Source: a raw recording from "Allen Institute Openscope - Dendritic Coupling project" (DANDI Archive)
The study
Awake, head-fixed mice expressing GCaMP6f in layer 2/3 or layer 5 pyramidal neurons watched a screen, free to run on a wheel, while two depths of a visual cortical area were imaged together. Mice were habituated to Gabor-patch sequences and natural movies, whose patterns were violated in later sessions. The project asks whether coupling between apical dendrites and cell bodies depends on how well visual input matches predictions.

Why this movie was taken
It is one excerpt of many recordings, not chosen for what it shows. Male mouse 661749 (Cux2-CreERT2;Camk2a-tTA;Ai93, 116 days), posteromedial visual area, layer 2/3 pyramidal neurons; GCaMP6f brightens when calcium rises with activity. Left: nominal 55 µm, aimed at apical dendrites (may include upper somata). Right: nominal 158 µm, aimed at cell bodies. Bright cells can ghost between panels. 160 frames, 0 to 50.12 s; 3 raw frames (9.5 Hz) averaged per frame, about 0.31 s. Motion-corrected and denoised; fixed contrast set separately per panel; scale not recorded. Movies, with 1 s blanks between: 'flower' reversed 0.8–9.8 s; 'Touch of Evil' forward then reversed 10.8–19.8; 'worms' forward 20.8–29.8; 'flower' forward then reversed 30.8–39.8; 'flower' forward 40.8–49.8. Recorded running speed 0 cm/s throughout.

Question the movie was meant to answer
Does brightness change in either plane during the clip, where and when, and does any change relate to the movies, the blanks or activity in the other plane?

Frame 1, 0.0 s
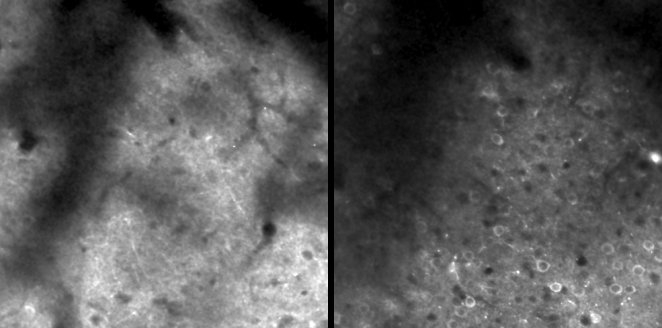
Layer 2/3 pyramidal neurons of the posteromedial visual area are sampled at two levels. Near the surface, apical tufts branch among axons, where they typically receive feedback from other areas as well as local input. About 100 µm deeper lie cell bodies, where inputs are integrated and spikes open calcium channels; GCaMP6f reports the resulting calcium rise, with a decay of a few hundred milliseconds. Familiar clips, some played in reverse, will probe whether tufts and somata respond together or separately. Which tuft belongs to which soma cannot be read from this frame.

In the shallow plane, the tissue is a dense felt of labelled processes with a few thin, straight dendrite segments, while surface vessels cast broad shadows and smaller vessels cut dark gaps. In the deeper plane, many somata appear as rings because the indicator is largely kept out of the nucleus; dark discs among them are probably unlabelled cells or vessels cut across.

The mouse is still and the first clip has not begun, so this is a pre-stimulus state. Most somata are dim rings, a few are brighter, and one compact body at the field's edge is filled with signal. That could mean firing, high indicator expression or an unhealthy, nucleus-filled cell; only change over time can separate these.

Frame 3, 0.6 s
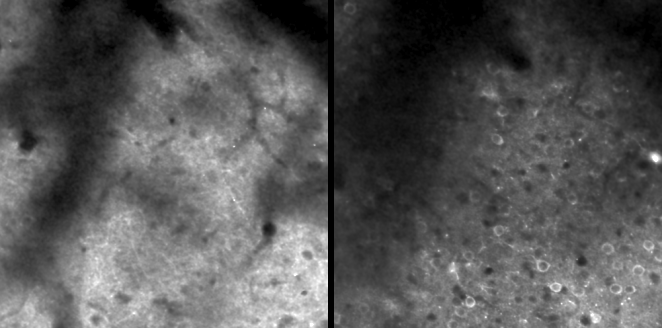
Several neurites at both depths are losing calcium before the first clip starts, probably the tail of transients that began before the excerpt. Two short bright segments in the shallow plane, beside the large vessel shadow and in the central neuropil, are still strong at 0.3 s but have nearly merged with the background by 0.6 s, while a long thin dendrite lower in that plane starts fading sooner. That pace suits calcium clearance plus GCaMP6f unbinding. A slight focus shift could also hide thin processes, but the vessel outlines hold steady and a neighbouring straight dendrite remains visible.

The activity behind this decay may have been spontaneous, or left over from an earlier clip or its ending; it cannot be a response to "flower", which has yet to begin or has only just begun.

Most deep somata keep their brightness, although one faint ring near the shadowed edge dims. Several deep puncta, short processes and an irregular patch in the upper-middle neuropil fade over the same frames, so the falling activity spans both planes. The compact filled body is unchanged, which slightly favours high expression or poor health over a brief burst of firing.

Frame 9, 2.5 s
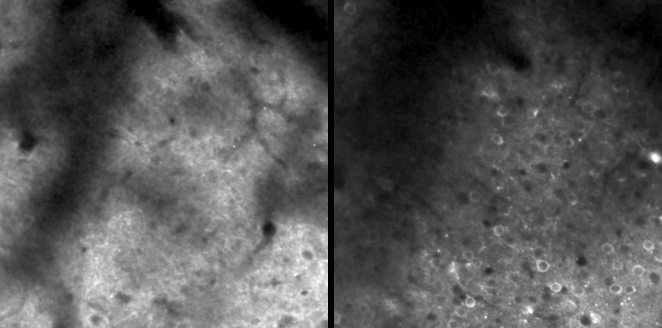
A few layer 2/3 neurons become active while most stay quiet, about a second into reversed "flower". Near the deep edge of the field, a cell body begins to brighten at about 1.6 s, peaks near 2.2 s and is still strong at 2.5 s. A second, well separated profile higher in the field, triangular with a thin process and probably a soma cut near its margin, brightens more weakly at 2.2 s and is already fading at 2.5 s. Such fast, local rises suit spike-driven calcium entry, since movement or focus drift should also have changed their stable neighbours.

No population-wide rise follows clip onset at 0.8 s. The two cells may be responding to features that appear later in the clip, or firing spontaneously; one presentation cannot decide.

In the shallow plane, the straight dendrite still visible at 0.6 s fades by about 1.3 s, so it too was probably finishing an earlier transient. The only clear shallow rise is a short bright neurite beside a dark vessel at 1.3–2.2 s; it lies far from both cells laterally, so nothing links it to them. The compact filled body remains steady.

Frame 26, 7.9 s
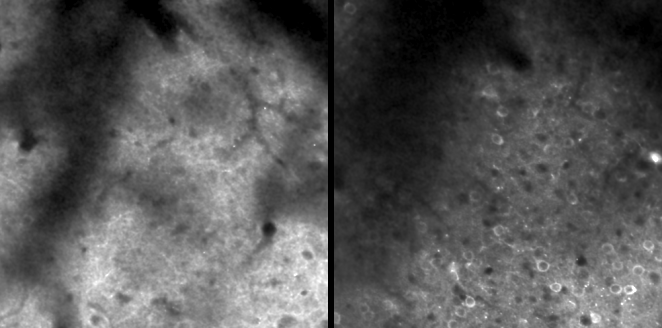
Activity stays sparse and brief as reversed "flower" continues, with different neurites and cells active at different moments. The lower soma from 2.5 s keeps about a third of its calcium rise at 3.5 s and is at baseline by 5.0 s; the weaker one recovers sooner. Both courses suit short spike bursts followed by clearance.

At 3.5 s short segments light up together in the central neuropil and lower patch of the shallow plane. By 3.8 s other shallow neurites join near the lower corner, along with a short, rod-shaped deep dendrite and nearby deep puncta; most have faded by 4.7 s. Such coactivity across depths could mean one cell's tuft and deeper dendrite, or shared input to several cells.

At 5.4 s a faint ring soma beside the large vessel shadow brightens in the shallow plane for under a second, so this plane includes at least one upper cell body. A diffuse deep patch beside a dark profile, probably an out-of-focus soma, stays active from about 4.4 to 7.2 s.

A curved string of deep puncta lights up at 6.6–6.9 s and has largely dimmed by 7.9 s; its beads suggest boutons, or possibly spines. By 7.9 s one of two neighbouring ring somata brightens strongly while its neighbour does not, favouring spiking over focus drift. The filled body remains steady.

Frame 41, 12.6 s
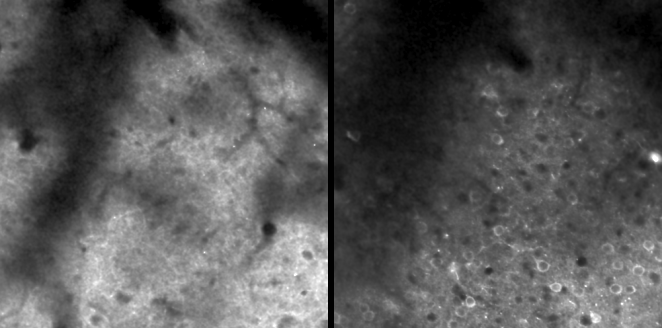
A deep neuron fires a brief burst just after "Touch of Evil" begins. At 11.0 s, about 0.2 s after clip onset, a triangular profile about as wide as neighbouring ring somata lights up with beaded dendrites leaving its corners. It peaks at 11.3 s and keeps about a quarter of its rise at 12.0 s. This is probably a cell body cut near its margin, its dendrites loaded by back-propagating spikes; a thick branch point is less likely. Two groups of deep puncta brighten between 10.7 and 11.3 s. The timing fits a response to the clip change, but one presentation cannot exclude coincidence.

The preceding clip change has its own activity. A shallow neurite at the lower side edge fires at 9.5–9.8 s, as "flower" ends. In the blank, at 10.1–10.4 s, an irregular deep patch in the upper-middle neuropil, a shallow spot at the lower edge and the straight shallow dendrite brighten. All three were also bright in the opening blank, so they may respond to the screen going blank.

The neighbour-pair soma is near baseline by 8.8 s, while another deep soma peaks at 8.5 s. Shallow neurites flash at 8.8 s. A soma in the shadowed region is bright at 12.0–12.3 s and dimmer by 12.6 s.

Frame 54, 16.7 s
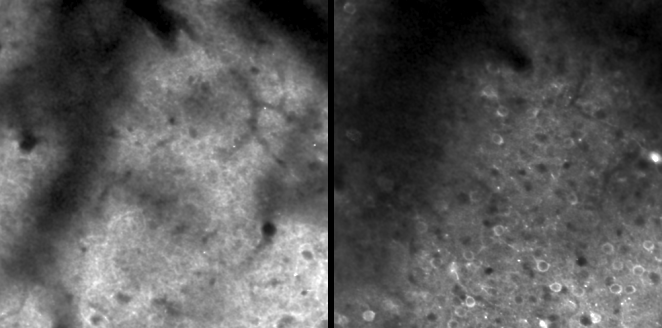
Three layer 2/3 neurons fire two bouts together during "Touch of Evil". At the deep plane's shadowed lower corner, one soma is a faint ring at 12.6 s, bright at 13.2 s, a faint ring again by 15.4 s and bright again at 16.1 s. Its neighbour at the corner follows the same two bouts, more weakly the first time. A third soma at the lower edge joins both, peaking about 0.3 s later each time, at 13.6 and 16.4 s. The fast rise and fall over one to two seconds suit spike bursts followed by calcium clearance.

Repeated recruitment of the same three cells favours a shared drive over chance, perhaps a recurring feature of the clip or a common input. It does not show that they excite one another. The reversal time is not given, so a replayed feature cannot be told from a spontaneous ensemble.

The soma dimming at 12.6 s reaches baseline by 13.2 s, while a few deep puncta and a short process flash at 13.2–13.6 s. The shallow plane shows no matching broad rise, only one punctum brightening from 13.2 to 14.2 s, perhaps a bouton or spine. By 16.7 s all three somata are past their peaks.

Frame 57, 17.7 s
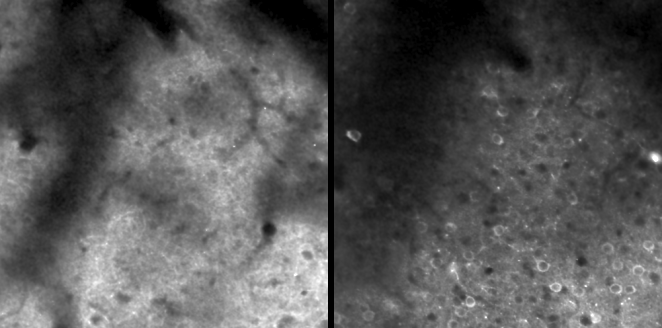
One layer 2/3 neuron resumes firing and a new one joins as "Touch of Evil" continues, while the three coactive cells recover. The new soma, at the margin of the deep plane's shadowed region, goes from a faint ring at 17.0 s to bright at 17.3 s and is already dimming by 17.7 s, which fits a short spike burst. The soma well inside the shadow begins to brighten at 17.3 s and is much stronger at 17.7 s; this is the cell that was bright at 12.0–12.3 s, so it is in its second bout of the clip. Its dark centre persists, so calcium is rising in nucleus-excluded cytoplasm. Neighbouring rings stay steady, arguing against focus drift.

The staggered timing could reflect different preferred features, one of them replayed when the clip runs backward, or unrelated spontaneous firing; it does not show that one cell drives the other.

The corner soma falls back to a faint ring by about 17.3 s, its neighbour with it, and the lower-edge soma has nearly lost its signal by 17.7 s, so these bouts were brief. The shallow plane shows no clear matching rise.

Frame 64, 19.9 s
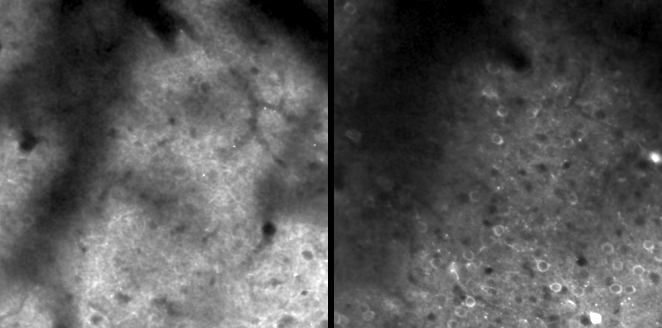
Layer 2/3 activity shifts again as "Touch of Evil" ends: one neuron finishes a fairly long bout while another builds to a very strong somatic signal. The soma inside the deep plane's shadow plateaus from about 18.0 to 18.9 s and is a faint ring by 19.9 s, which suits about a second of repeated spiking, then clearance. Its two bouts, near 12.4 and 18.4 s, lie almost symmetrically about the clip's midpoint, as expected if one feature was replayed in reverse from there; with one presentation this stays a guess. The soma at the shadow margin had faded by about 18.0 s.

At the deep plane's lower edge, a moderately bright soma brightens sharply by 19.5 s and peaks at 19.9 s, when its whole profile is filled, probably by strong burst firing seen above or below the nucleus. Its rise begins before the clip ends at 19.8 s, so the blank cannot have triggered it; a late clip feature or spontaneous firing could.

The three cells coactive at 13.2 and 16.1 s rise again, weakly, at 19.2–20 s, so their grouping persists. In the shallow plane, one punctum brightens from about 19.2 s, perhaps a bouton or spine; nothing connects it with the somata.

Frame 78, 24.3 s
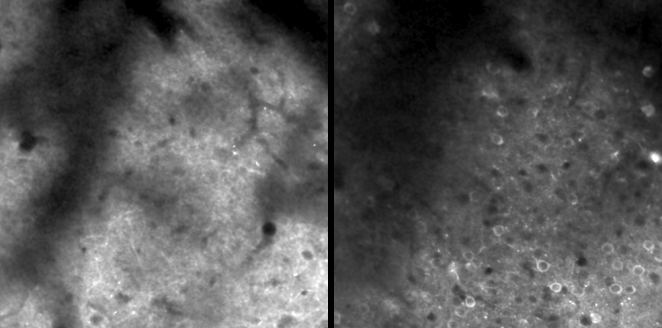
Coactivity appears in both planes soon after "worms" starts, then a few other layer 2/3 neurons become active. At 21.4 s, about 0.6 s after onset, a forked shallow neurite around a small vessel, neurites at the shallow lower edge and a thin oblique deep neurite among the lower somata brighten in the same frame. They fade together by 22.1 s and are gone by 22.4 s. The deep string of puncta active at 6.9 s lights up too but decays more slowly, so it probably belongs to another cell. One cell's tuft and deeper dendrite could explain the matched course, as could shared visual drive.

During the preceding blank, the strongly active lower-edge soma is already losing calcium, while an upper ring soma brightens at 20.5 s and has largely recovered by 21.4 s, so activity does not need a movie on screen. The shallow lower-edge spot that lit up in the earlier blanks brightens again at 20.2 s, supporting a response to the screen going blank.

A soma at the field's edge lights up from 23.3 s. By 24.3 s a second above it, another in the shadowed far corner and a short deep neurite join it, as shallow segments flash in the neuropil. This may reflect a clip feature; the filled body stays steady.

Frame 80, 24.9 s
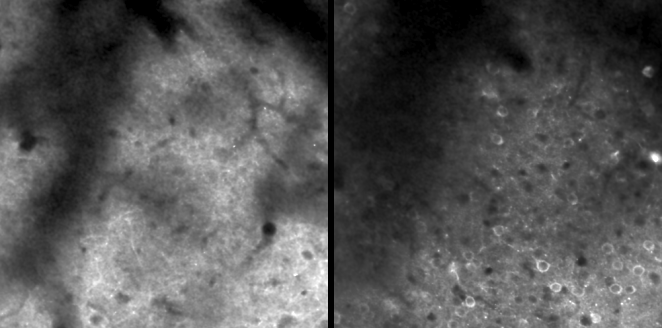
The coactive group from 24.3 s is partly ending its burst, with little new activity, as expected when a few neurons fire briefly and then clear calcium. In the shallow plane, the short neuropil segments are already weaker at 24.6 s and merge with the background by 24.9 s. One punctum beside them stays visible, as do two others farther away, so focus loss is an unlikely cause. The persistent puncta may be boutons or spines with high resting signal, while the fading segments are probably pieces of one or more active dendrites or axons.

In the deep plane, the first-active edge soma fades almost completely and the far-corner soma returns to a faint ring. The soma above the first is still near its peak, and so is the short deep neurite, suggesting later or longer firing in those two. The falls in both planes overlap in time, yet that does not show one cell's tuft and body. "Worms" continues, so activity declines without the stimulus ending.

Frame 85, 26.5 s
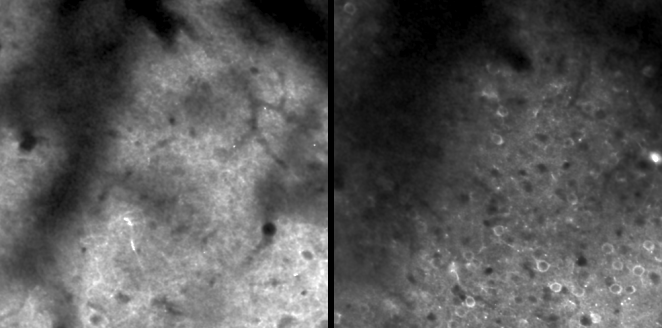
A superficial dendrite in layer 2/3 suddenly fills with calcium about 5.7 s into "worms", while the deep neurons active earlier finish their bouts. Beside the large vessel shadow, a hooked piece and a short straight segment stay faint from 24.9 to 25.8 s, gain at most slightly by 26.2 s, then brighten sharply together at 26.5 s. Their alignment and shared timing suggest one dendrite, with the gap between them probably lying out of plane. The thin continuation below the straight piece rises only about a fifth as much, so calcium may be confined to part of the branch, or that stretch may be only partly in focus. Back-propagating spikes or a local dendritic spike could produce this; in slices of mouse layer 2/3, back-propagating spikes fail to admit calcium in some branches while filling their sisters [PMC8979587].

No in-focus ring soma brightens with it. A diffuse, cell-sized deep patch does, but it starts one frame earlier, at 26.2 s, and lies far to the side, so it cannot be called the parent. The edge soma still active at 24.9 s fades to a faint ring by about 26.2 s, and the short deep neurite also fades, so their calcium was clearing before the dendrite fired.

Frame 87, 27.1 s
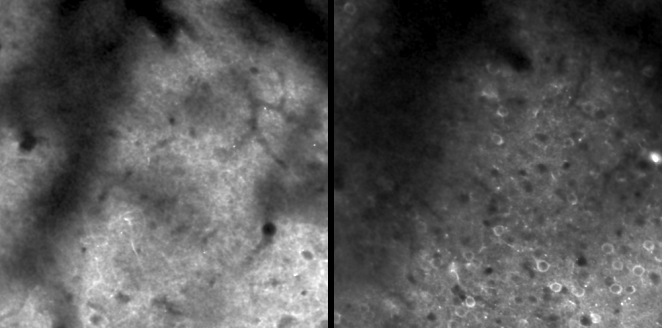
The superficial dendrite that fired at 26.5 s is already clearing its calcium, so its event was brief rather than a sustained plateau. The hooked piece and the straight segment are both weaker but still distinct at 26.8 s, and by 27.1 s only faint traces remain. Their shared decline, after a shared rise, strengthens the case that they belong to one dendrite. A fall over about 0.6 s suits a single short burst or local dendritic spike, followed by calcium extrusion and buffering and GCaMP6f unbinding. Nearby puncta and vessel outlines hold steady, which argues against the branch leaving focus.

"Worms" is still playing, so the response, if it was one, was to a passing feature rather than to the clip as a whole. The diffuse deep patch fades over the same frames, and a cup-shaped soma margin among the lower deep somata brightens briefly at 26.8–27.1 s. Neither matches the dendrite's rise frame for frame, and the filled body is unchanged. This leaves open whether the dendrite fired locally or its parent soma lies outside the deep plane.

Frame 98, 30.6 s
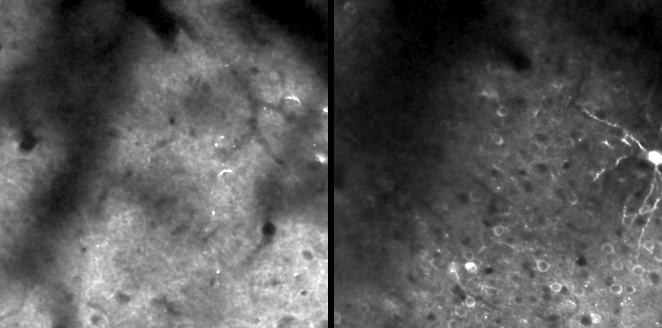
The compact filled body at the deep plane's edge fires its first clear burst of the clip, and calcium floods its dendrites. The cell and its faint processes are steady through 29.9 s; a small rise appears at 30.3 s, and by 30.6 s its body is much brighter and long, beaded dendrites stand out in several directions. Back-propagating spikes, probably a strong burst, would load the branches this way. The cell is therefore excitable, so the earlier suggestion of poor health loses ground, though high expression may still explain its bright, filled resting look.

A well separated lower soma also lights up by 30.6 s, while most rings stay unchanged. In the shallow plane, curved dendrite segments and several separate puncta rise in the same two frames. They could include this cell's tuft, but no continuous path links them, and the edge spot directly above the body may be a ghost.

"Worms" ended at 29.8 s, so the timing fits an offset response or spontaneous firing better than the next "flower" clip, due at 30.8 s. Other structures do repeat at clip ends: the shallow side-edge neurite fires at 29.6–29.9 s as it did at 9.5–9.8 s, and at 30.3 s the deep upper-middle patch and the shallow lower-edge spot brighten as in earlier blanks.

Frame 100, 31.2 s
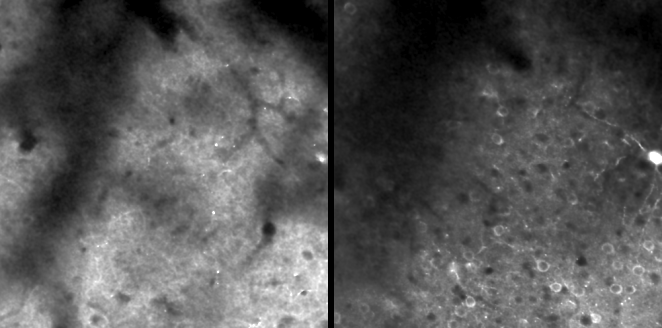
The strongly active edge neuron clears calcium from its dendrites while its cell body stays bright. Its branches dim slightly by 30.9 s and much more by 31.2 s, the thin lower ones becoming faint beaded traces. In other neurons, thin dendrites usually extrude calcium faster than somata because of their high surface-to-volume ratio; here the body is clipped to white, so its own decline could be hidden. The joint fade across branches fits the end of one cell-wide burst.

The lower soma active at 30.6 s dims by 30.9 s and is nearly lost by 31.2 s. The shallow curved segments fade on a similar schedule, which still permits a shared source but does not prove one. The edge spot in the shallow plane instead stays bright like the deep body, strengthening the ghost reading.

"Flower" starts at 30.8 s amid this decay, with no population-wide rise by 31.2 s. Only a small cluster at the shallow plane's lower edge brightens, possibly an early response, near where neurites lit up after "worms" onset.

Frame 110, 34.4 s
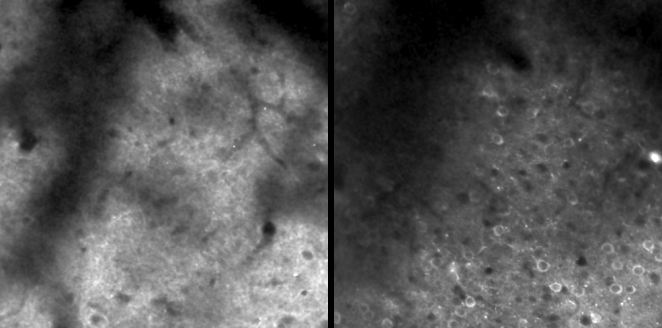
The edge neuron continues to recover from its burst, its dendrites clearing calcium well before its body. Distal and proximal branches fall together and are at resting level by about 31.8–32.2 s; the short proximal stretch still faintly visible at 34.4 s was equally visible before the burst. The clipped body shrinks back to its compact form only by about 34 s, showing that its calcium outlasted that of its branches. The shallow edge spot fades with it, further supporting a ghost. Most scattered shallow puncta are lost by 32.2 s, compatible with a shared source but not proof of one.

At 31.5–31.8 s, about 0.7 s into "flower", the forked shallow neurite, the shallow lower-edge cluster and the thin oblique deep neurite light up together, and are nearly gone by 32.2 s. The same three fired together after "worms" onset. This repeat makes one cell's tuft and deeper dendrite, or a strongly shared input, more likely, and an onset response possible.

A deep neurite beside an edge soma flashes alone at 32.8 s. The diffuse deep patch active during reversed "flower" brightens again from 32.5 s, peaks at 33.1–33.4 s and fades by 34.4 s. A few other deep profiles begin to brighten at 34.1–34.4 s, so the deep plane does not fall silent.

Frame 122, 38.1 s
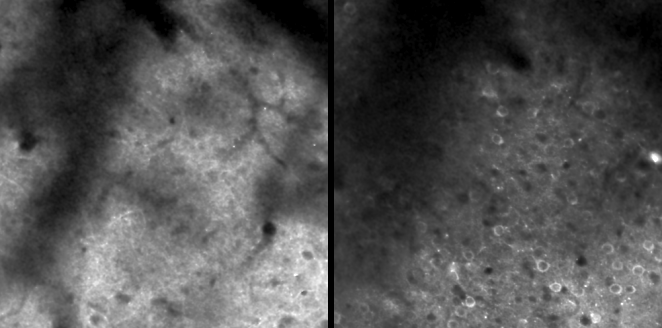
A group of neurites at both depths fires together late in "flower". In the shallow plane a short segment in the central neuropil flashes at 36.6–37.2 s and is gone by 38.1 s, with a punctum in the lower patch on a similar course. Shallow neurites near the lower corner and the short, rod-shaped deep dendrite rise with it, and both show two peaks, at 36.6 and 37.2 s. Nothing appears at the corresponding spots in the opposite plane, so these are not ghosts. Their matched double peak suggests one neuron's tuft and deeper dendrite, though shared drive remains possible. The same group fired together at 3.5–4.4 s, during reversed "flower", and not in the clips between, which suggests a feature of that movie.

Beside the lower patch, other activity is separate. A spot near a short, straight dendrite brightens at 35.6 s, another at its end at 36.3 s, and much of the segment at 37.2–37.5 s. The spots could be active spines or crossing boutons; the sequence does not show that they triggered the branch-wide event.

One deep soma that fired at 8.5 s brightens weakly at 36.2 s, but most deep somata hold steady and the filled edge cell stays compact. Neighbours are stable, which argues against focus drift.

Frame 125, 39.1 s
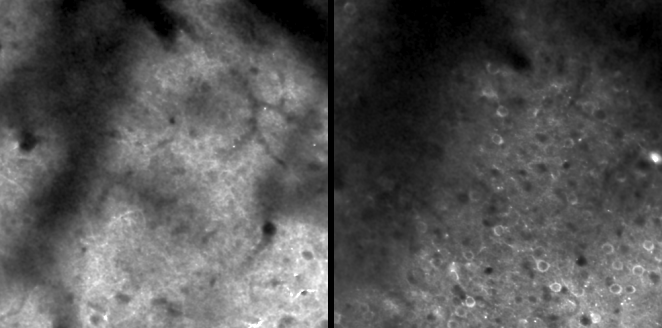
The forked superficial dendrite fires again late in "flower", about 1.3 s before the clip ends, together with its deep partner. Its arms and branch point, beside a small vessel, are near background at 38.1 s and fill together by 38.5 s; they stay strong at 38.8 s, and mostly short beaded traces remain by 39.1 s. Filling of a whole fork within one frame suits back-propagating spikes or a dendritic spike more than input to isolated spines.

Neurites at the shallow plane's lower edge rise in the same frame and fade a little more slowly. The thin oblique deep neurite among the lower somata also brightens at 38.5–38.8 s and is gone by 39.1 s. These three have now fired together at 21.4, 31.5 and 38.5 s, so they very probably belong to one neuron, or else share an unusually tight drive. In layer 5 neurons, almost all tuft events are also visible in the soma [PMC6974354]; whether this layer 2/3 cell behaves likewise cannot be seen, since no deep cell body clearly joins.

This mid-clip event shows that clip onset is not required to activate the group. A short neurite across the large vessel shadow flashes with it at 38.8 s but was silent in the two earlier events, so it is probably separate.

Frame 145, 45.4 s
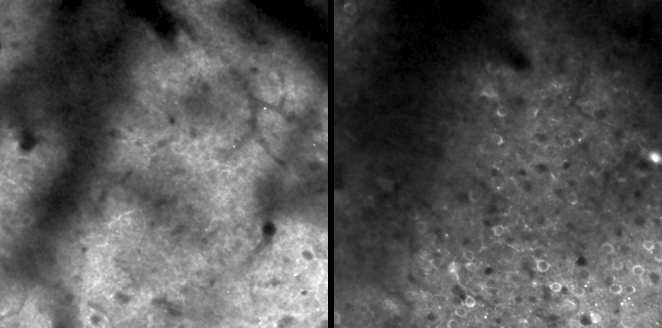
Layer 2/3 is mostly quiet across the end of one "flower" clip, the blank and the first 4.6 s of the next, but a few familiar structures return. The superficial fork and lower-edge neurites finish clearing calcium by 40.0 s. In the blank, at 40.0–40.3 s, the deep upper-middle patch, the shallow lower-edge spot and the straight shallow dendrite brighten once more. They did so in the opening blank and at 10.1 s, and some of them at 20.2 and 30.3 s, so a response to the screen going blank is now a strong reading. A few deep puncta near the lower somata also flash.

"Flower" starts at 40.8 s, yet the fork, the lower-edge neurites and their deep partner stay dark until 44.1–44.4 s, when all three rise weakly together, a fourth time. This further supports a single neuron and further weakens an onset response.

The diffuse deep patch that was active in both earlier "flower" clips brightens at 42.9–43.5 s, having been quiet during "Touch of Evil" and "worms". The short straight shallow dendrite active at 37.5 s brightens again at 44.1–44.8 s and is near rest by 45.4 s, so this branch is recruited repeatedly. Deep ring somata and the filled edge cell stay near baseline.

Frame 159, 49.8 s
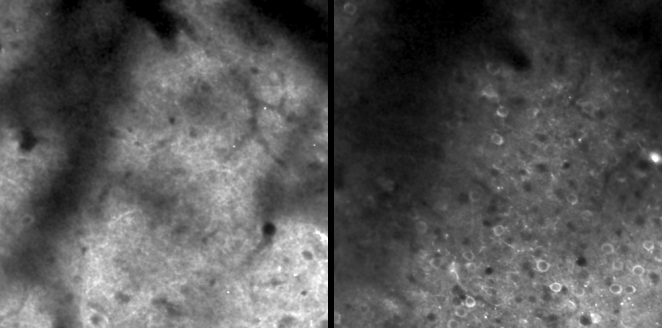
The superficial cell body that fired at 5.4 s fires again about 7.4 s into "flower". Beside the large vessel shadow, this upper soma is a faint ring through 47.6 s, bright at 48.2–48.5 s and faint again by 48.8 s. Its dark centre fits cytoplasmic GCaMP6f kept out of the nucleus, and the fast rise and clearance suit spiking. Nothing brightens at the corresponding deep spot, so a ghost is unlikely.

At 46.6–47.0 s the short neurite in the central neuropil, shallow neurites near the lower corner, the rod-shaped deep dendrite and nearby deep puncta brighten together, then fade by 47.6 s. This group fired at 3.5–4.4 s in reversed "flower" and at 36.6–37.2 s in the clip that began forward. The present event comes about 6 s after clip onset, the reversed one about 6 s before clip end, so both fall near the same point of the movie; a visual feature is the likeliest drive.

The neurite at the shallow side edge rises from 49.5 s and is strong at 49.8 s, as the clip ends. It did the same at 9.5–9.8 and 29.6–29.9 s. Because the rise starts just before or at the ending, anticipation of the end and an offset response cannot be separated. Deep ring somata remain near baseline.

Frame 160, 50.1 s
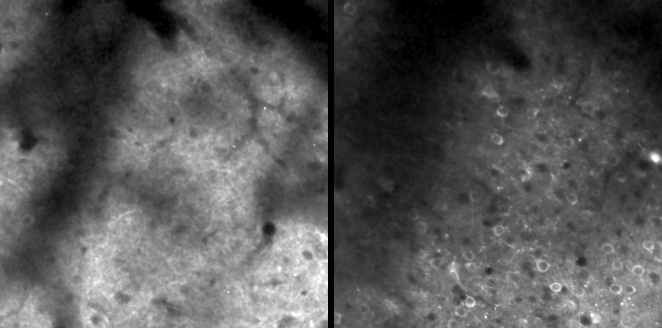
A deep structure and a shallow one gain calcium again as "flower" gives way to the blank. The irregular patch between two dark profiles in the upper-middle deep neuropil, probably a dendrite or a cell body cut across its margin, begins to rise at 49.5–49.8 s and is clearly brighter at 50.1 s. The small spot at the shallow lower edge rises with it, while neighbouring rings and puncta hold steady, which argues against focus drift. The deep patch also brightened at 0.0, 10.1, 30.3 and 40.3 s, and the shallow spot in every blank, with little activity of this size in between. This repetition supports a response to the screen going blank, or to its expected timing, in both planes. The recording stops before the decay can be followed.

The shallow side-edge neurites are past their peak, dimming from their level at 49.8 s.

Across the clip, activity is sparse, brief and local. No clip boundary recruits the population, but a few structures are locked to clip ends and others to a point in "flower". Two sets of shallow neurites each fire repeatedly with a deep neurite, which makes a shared parent cell likely, although no cell body can be traced to a tuft.

